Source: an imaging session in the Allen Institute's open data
# A few loud cells in visual cortex, and a mouse that brakes before all the answers are in

A running mouse watches the same photograph flash again and again. When a different one appears, it brakes. Within about 200 ms its speed has halved, although the picture is still on the screen and the lick that earns water is a quarter of a second away. At that moment about 40% of the picture-selective neurons recorded in its primary visual cortex have yet to reach their peak. Some will not fire until the picture has gone.

This session shows what the cortex can offer in so short a time, and what it does afterwards. Most excitatory cells rarely fire enough to be seen, while a few respond so dependably that eight of them can name eight pictures. The early responses are modestly larger when the picture has changed. A middle depth carries on firing into the blank that follows, and its three busiest cells are most active when the screen is grey.

## The circuit and the experiment

Primary visual cortex receives signals from the eye by way of the thalamus, mainly in layer 4. Excitatory cells in layers 2 and 3 recombine that input and pass it to other cortical areas, and layer 5 sends much of the output to subcortical targets. Local inhibitory cells, which were not visible here, limit which excitatory cells fire and when.

The Allen Institute imaged 365 excitatory cells at once in one adult male mouse. There were 60 cells at a depth of 67 µm, at the top of layer 2, and 208 at 175 µm, within layer 2/3. Another 97 lay at 371 µm, near the border of layers 4 and 5. These layers are inferred from depth alone. The cells made the calcium indicator GCaMP6f and were sampled about 11 times a second. An "event" below is a sudden brightening, probably a burst of spikes. Single spikes will often have been missed.

For an hour, one of eight natural pictures flashed for 250 ms every 750 ms, with grey in between. The picture changed 250 times, five of them with free water. Otherwise a lick within 750 ms of a change earned water, and licking too soon postponed the next change. On 166 occasions a flash was omitted. Five minutes of grey screen came before and after the task, and a short film closed the session. The mouse knew the pictures from 37 earlier sessions. It worked for 42 minutes, scoring on 93 of 144 changes and licking too soon about 300 times. Then it largely gave up, scoring on 3 of 101.

## A few cells do most of the firing

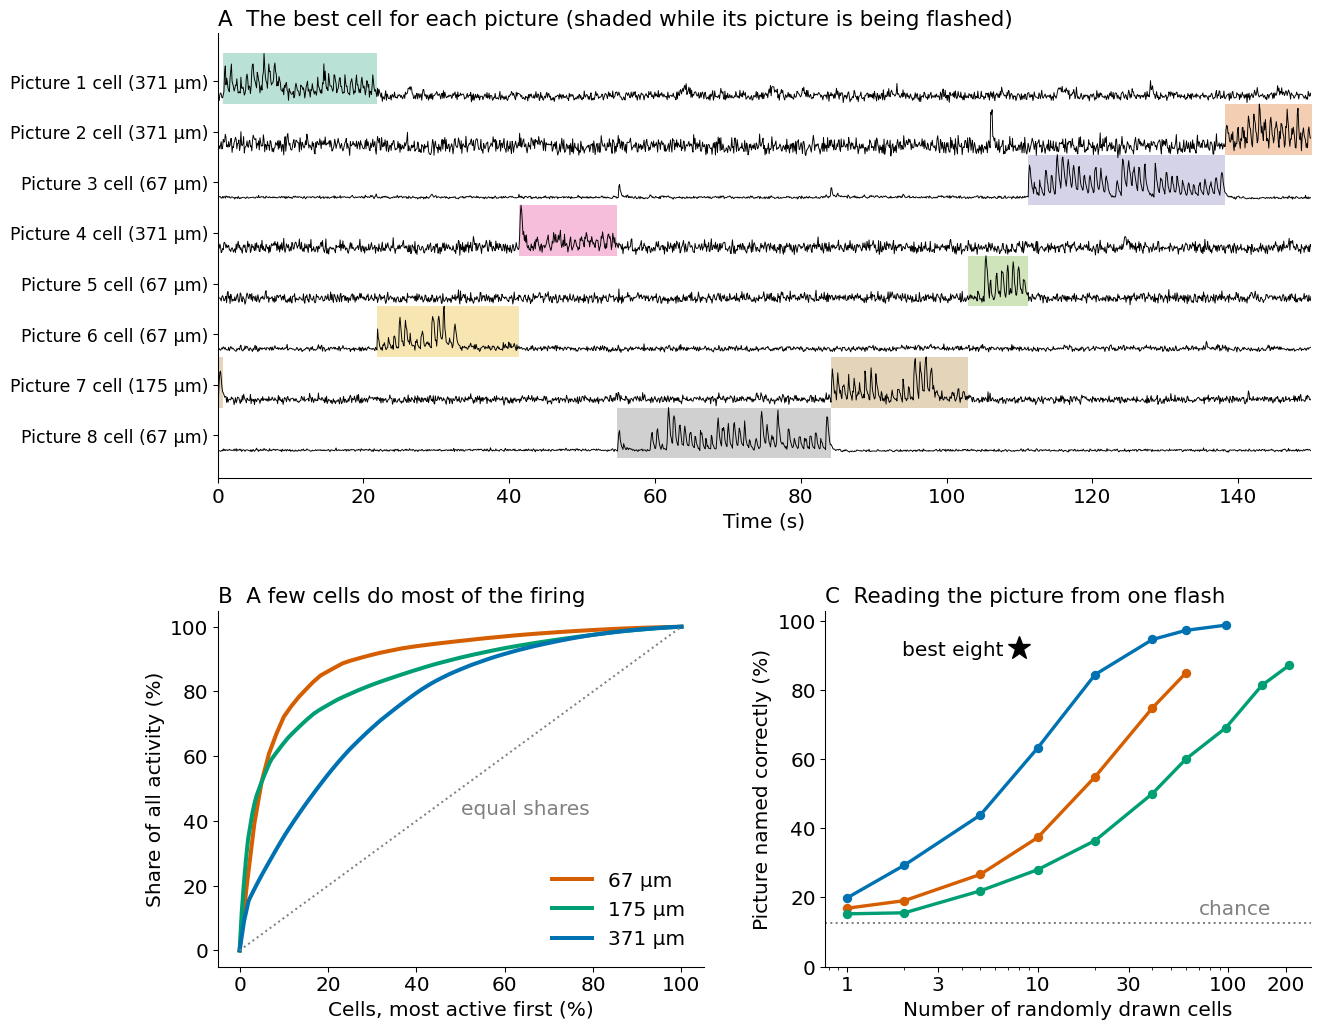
The typical cell at the two upper depths produced about one detected event a minute, and the typical deep cell two or three. Only 2 to 4% of cells had an event in any one cycle of picture and grey. Half of all activity, with events weighted by their size, came from 3 of the 60 top cells, 10 of the 208 middle cells and 18 of the 97 deep cells (panel B). Counting every event equally, it took 7, 34 and 20 cells. A median event added 22 to 32% to a cell's resting brightness. The largest one in a hundred, summed over the length of the burst, exceeded the median 20-fold at the top, 16-fold in the middle and 7-fold in the deep plane.

In all, 152 cells had events that clearly favoured some pictures over others. These selective cells made up 28% of the top cells, 33% of the middle cells and 68% of the deep cells. Fainter brightening revealed some preference in nearly four cells out of five, though part of that may be light from neighbours. The selective top cells were the most exclusive. Their second-best picture typically drew 6% of the response to their best, against about 40% at the other depths. This contrast shrank among strong responders (3% against 11 to 16%), so signal strength explains part of it. One top cell fired on 89% of the flashes of its picture and on 2% of all others. Such dependability was rare: only 15 cells had a detected event on more than half of their preferred flashes.

Many quiet cells had probably not been shown what they respond to best. Of the 213 cells whose events favoured no picture, 57% responded repeatably to the film, much like the 61% of selective cells that did. Conversely, 11 of the 15 dependable cells fell to less than a third of their task activity during the film.

The likely mechanism is a high firing threshold under strong inhibition, so that a cell responds only when a scene closely matches its inputs. Other work has also found responsive cells becoming more common from layer 2 down to layer 4 (O'Herron and colleagues, 2020). Whether weeks of training created these specialists cannot be told from one session.

## Eight cells name eight pictures

A simple weighted sum of all the cells identified the picture on 99% of single flashes it had not been trained on, where chance is 12.5%. The best cell for each picture, chosen on separate trials, made a team of eight that scored 92%. The team in panel A draws on all three depths, but teams taken mostly from the deep plane did as well. Randomly drawn cells did far worse. Twenty of them scored 55% at the top, 36% in the middle and 84% in the deep plane (panel C).

The upper depths therefore held much of their information in a few cells, and a downstream neuron would need to be wired to the right ones. In the deep plane almost any few dozen would do. That advantage needs caution, because the deep image was blurrier and the glow of the tissue around its cells identified the picture 95% of the time on its own. Some of what each deep cell seems to know may come from its neighbours.

The code was stable and visual. A readout learned in the first 20 minutes scored 96% in the last 20, while running, pupil size, licking and brain movement together scored at chance. The result agrees with the finding that a natural image can be recovered from a small number of highly responsive cells (Yoshida and Ohki, 2020).

## The middle depth keeps answering after the picture has gone

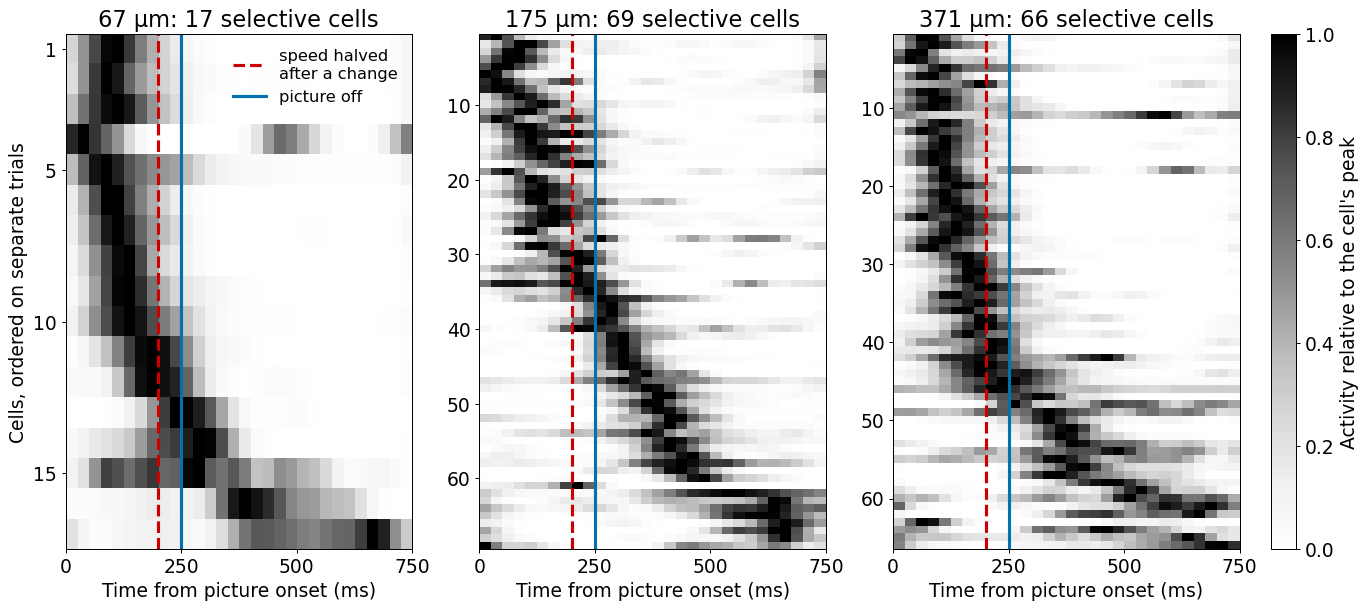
Each row in this figure is one selective cell responding to its preferred picture. Peak times allow for the 50 ms or so that passes, on average, before a brightening is sampled. Activity in the tissue began to rise about 50 ms after picture onset at every depth, but individual cells peaked anywhere from the first 100 ms to beyond 600 ms. Most kept their place in the order. For 79% of cells, peak times from separate halves of the trials agreed within 50 ms.

The top and deep cells mostly fired while the picture was on, with median peaks near 140 and 160 ms. The median at 175 µm was about 240 ms. There, 33 of 69 selective cells peaked after the picture had disappeared, compared with 19 of 66 deep cells. Among the stronger responders the split was sharper, at 11 of 21 middle cells and 6 of 32 deep cells. The top sample, with 5 late cells in 17, was too small to rank. A relay from one layer to the next takes only milliseconds, too fast to see here and far too fast to explain such delays.

These late peaks are not the indicator's afterglow. In at least three quarters of the late middle cells, raw brightness was clearly climbing around the late peak, and the surrounding tissue barely changed. Most late cells also responded when the mouse stood still, though more weakly.

The late cells still carried the picture's identity. Using discrete events alone, so that lingering fluorescence counts for little, the population named the picture 80% of the time during the flash. It scored 52% in roughly the quarter-second after the picture vanished, and 32% in the remainder of the gap. The message had partly moved to different cells, since a readout trained during the flash scored only 24% just after it.

The simplest explanation is that a picture's disappearance is itself a stimulus, brightening the places it had darkened and darkening the rest. Rebound from inhibition could add the longer delays. The late firing leaves a trace of the last picture, but nothing here shows that the mouse uses it as a memory.

## The mouse brakes while many cells have yet to peak

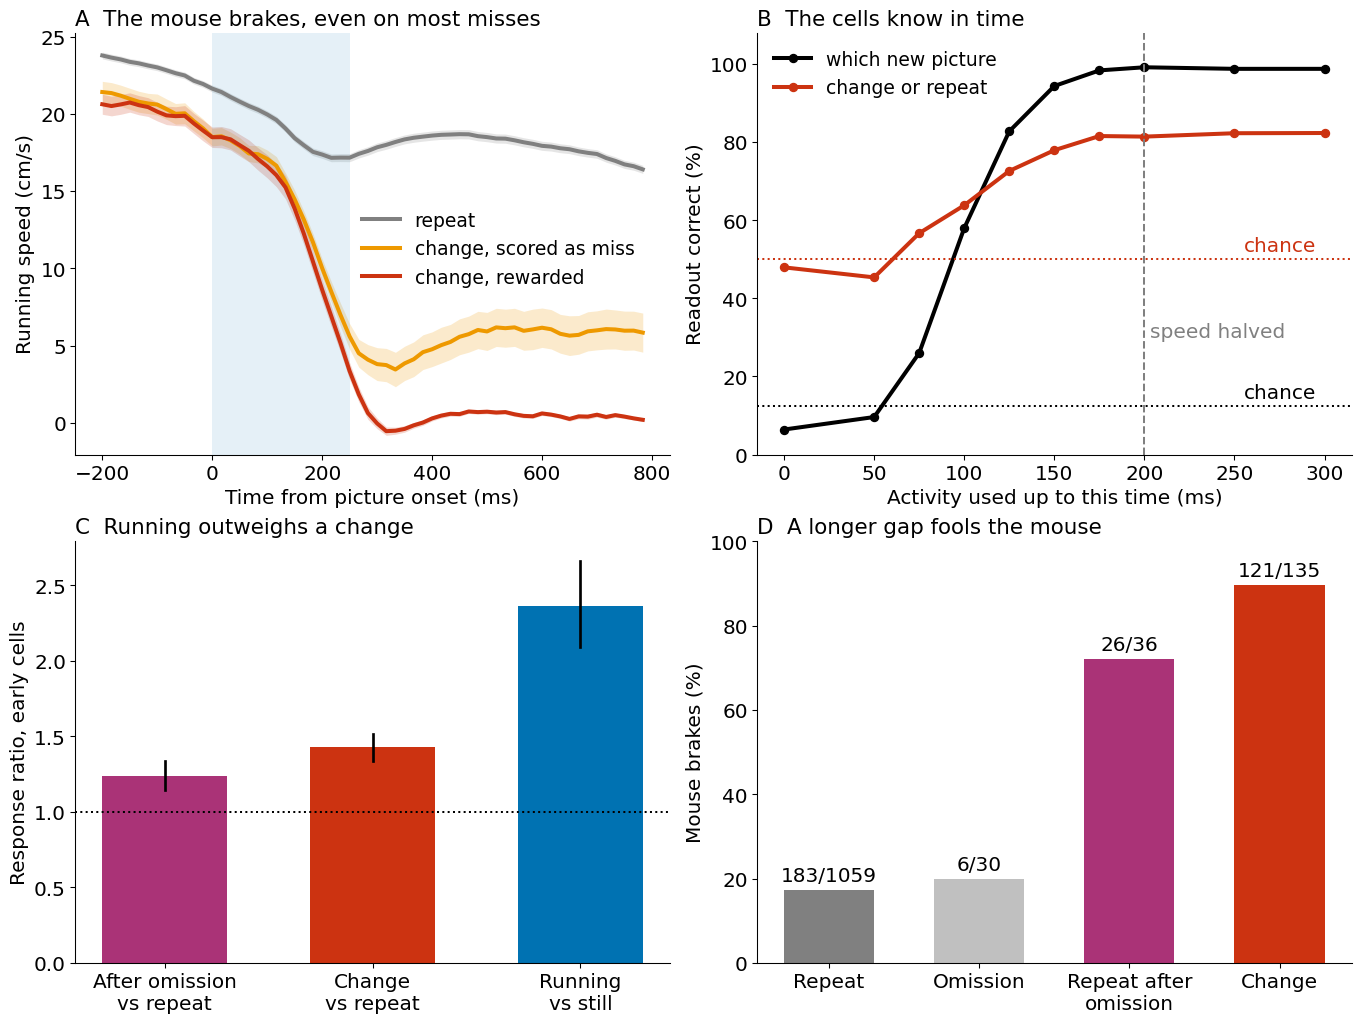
The mouse usually ran while it waited and stopped in order to lick, so its legs revealed its choice well before its tongue. Call it braking when a running mouse loses more than half its speed. During the working period it braked at 121 of 135 changes (90%) and at 17% of comparable repeats. Speed had halved by a median of 200 ms, whereas the median rewarded lick came at about 460 ms.

This alters the meaning of a miss. The mouse braked on 35 of the 48 misses that began while it was running, just as promptly as on hits (panel A). On 32 of all 51 misses in the working period it licked within a second, just too late for water. Most misses in this period were thus changes it had noticed. Fittingly, the early cells, those peaking while the picture was on, responded equally on hits and misses (ratio 1.01, 95% interval 0.88 to 1.15).

The cortex was probably fast enough, though with little to spare. The new picture could be named 58% of the time from activity up to 100 ms, and 94% of the time by 150 ms (panel B). By 150 ms the cells also ranked a change above a repeat in 78% of comparisons, where chance is 50%. The figure was 75% when the mouse ran straight through without braking, so the signal is not a product of stopping. Running speed itself began to distinguish changes from repeats at about 150 to 170 ms, and the command to the legs must have left earlier still. These times are uncertain by a few tens of milliseconds.

By 200 ms the selective cells had delivered nearly two thirds of their summed response to a change. Yet 40% of them had still to peak (48% on repeats), as had about a quarter of the more reliable ones. Their peak firing cannot have started the stop. If this patch of cortex contributes, it does so through the leading edge of its response. That fits silencing experiments in another task, in which the first 40 to 80 ms of activity in visual cortex sufficed for a discrimination (Resulaj and colleagues, 2018).

## A longer gap makes an old picture look new

Early cells responded 1.43 times as strongly when their picture arrived as a change as when it was a well-worn repeat (interval 1.34 to 1.52; panel C). The ratio was 1.46 during uninterrupted running and 1.34 after the mouse had stopped working. The boost faded slowly: in that last period, the next four flashes still drew about 1.2 times the well-worn response. Late cells showed no consistent boost. Change was a much more thinly spread signal than identity. Twenty random cells told change from repeat in 61% of comparisons, 100 cells in 72%, and the whole population in 82%.

The likely cause is adaptation: a repeated picture weakens the pathway it uses, and a new picture finds a rested one. If so, a pause should restore part of the response and fool the mouse. Both happened. After one omitted flash, the same old picture drew 1.24 times the usual response (1.14 to 1.34), recovering roughly half of the difference. When the mouse was running and had not licked for a few seconds, as before a real change, it braked on only 6 of 30 omissions, no more than on repeats. But it braked at 26 of the 36 flashes that followed one (panel D), where about 6 would be expected. Including flashes that came soon after a lick lowers that rate from 72% to 44%.

Hu and colleagues (2021) described the same error in licking in this task, and reproduced it with a model whose only memory was temporarily weakened synapses. This mouse went on to lick at about half of those 36 flashes, despite ten earlier sessions containing omissions.

One result goes against a direct link from these cells to the choice. On ordinary repeats, their early change signal did not predict when the mouse would brake by mistake (52%, against a chance level of 50%). Responses were 1.27 times larger on changes that triggered braking than on those that did not, but only 14 changes were of the second kind. The decision may draw on far more cortex than was seen here, and many false stops may be guesses.

## Running matters more than a change does

In the last 18 minutes the mouse alternated between running and resting, with almost no rewards to confuse the comparison. Early cells responded 2.4 times as strongly during running (2.1 to 2.7). The pupil was also 31% wider, so movement and arousal are hard to separate. This gain exceeded the effect of a change. A new picture seen at rest drew only 0.58 of the response to a repeated picture seen on the run. In the same way, when the mouse stopped to drink, the next flash drew 0.44 of the usual repeat response.

Giving up the task did not weaken the cells. With the mouse running in both cases, responses to changes during work were within about 10% of those after it quit. The picture remained readable on 97% of the changes it missed after quitting. The loss of interest presumably arose elsewhere in the brain.

Running is well known to amplify visual responses in mice, probably through neuromodulators and altered local inhibition. The consequence here is that no fixed threshold on response size could detect changes in both states. One guess is that downstream circuits compare each response with those just before it.

## Three cells make an omission response

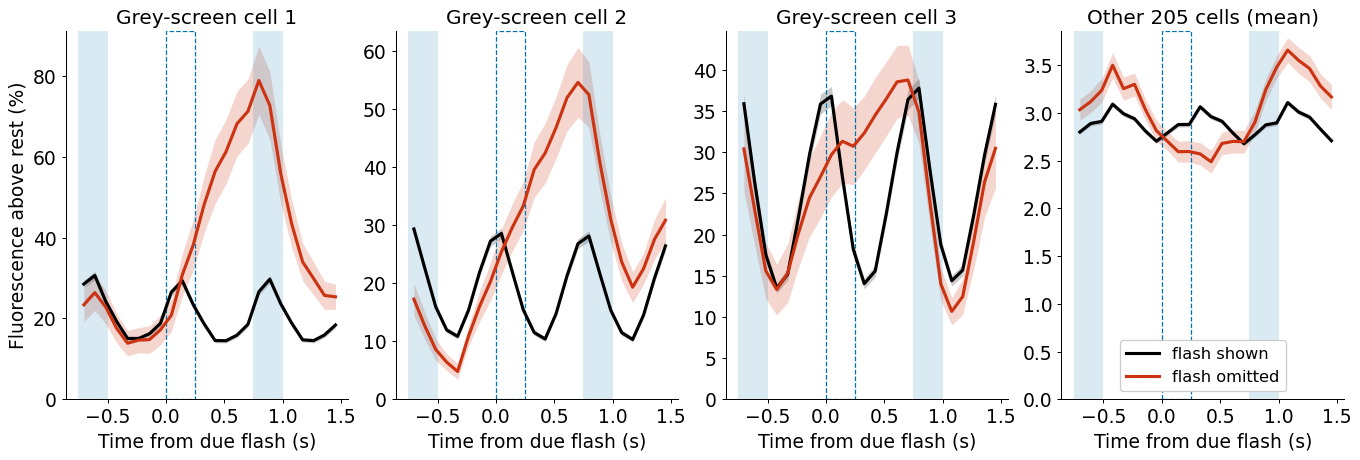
When a flash was omitted, summed event activity at 175 µm rose by 36%, while at the other two depths it fell. This looks like a layer announcing a broken expectation, but the average cell there grew no brighter, and the rise came almost entirely from large bursts in three cells. They supplied 68% of that depth's event activity during omissions, and without them the remainder fell by 45%. Across all depths, only 8 of 365 cells reliably increased their event activity.

The three were also the busiest cells at their depth over the whole task, and they ranked among its four most active during both long grey periods, when no flash was due. Two of them fired in the ordinary gaps between pictures, and each flash cut their activity by 97 to 98%. An omission let their firing continue until the next picture shut it off (cells 2 and 3 in the figure). The other, cell 1, was excited by one picture, but its activity during omissions was about five times that on the preceding flash. Cells 1 and 2 responded to omissions both during running and at rest. The rises were absent from the surrounding tissue.

The probable mechanism is release from the inhibition that pictures recruit. Electrical recordings in this task likewise show firing that ramps through an omission without a break at the expected time (Nitzan and Buzsáki, 2025). Inhibitory VIP cells, which can free excitatory cells from other inhibition, ramp in the same gaps when pictures are familiar (Garrett and colleagues, 2020). They could be assisting, but that is a guess.

Simple release is not quite the whole account. The three cells were 1.6 to 3.5 times as active during omissions as on the long grey screen after the task, or 1.3 to 2.9 times with the mouse running in both cases. Their level also depended on which picture had come before. A rebound that varies with the preceding picture would explain both facts. A contribution from expectation cannot be excluded, because the rhythm of the flashes never varied.

## How far this reaches

These are correlations from one mouse, with one field of view at each depth. A difference between depths could partly reflect the particular patch sampled. Cells that never fired were probably never found, so the true population is likely to include more silent cells. The two upper planes brightened by about a third over the hour, perhaps from a slow shift of focus, although picture preferences held. At least one top "cell" followed a nearby middle cell so closely that it is probably that cell's dendrite.

Within those limits, the session separates two things that an average over each flash would merge. The first 150 ms of activity names the picture and marks a change, probably early enough to guide the stop, though nothing here shows that it does. The several hundred milliseconds that follow, richer at 175 µm than in the deep plane, go on describing a picture that the mouse has already begun to act on.

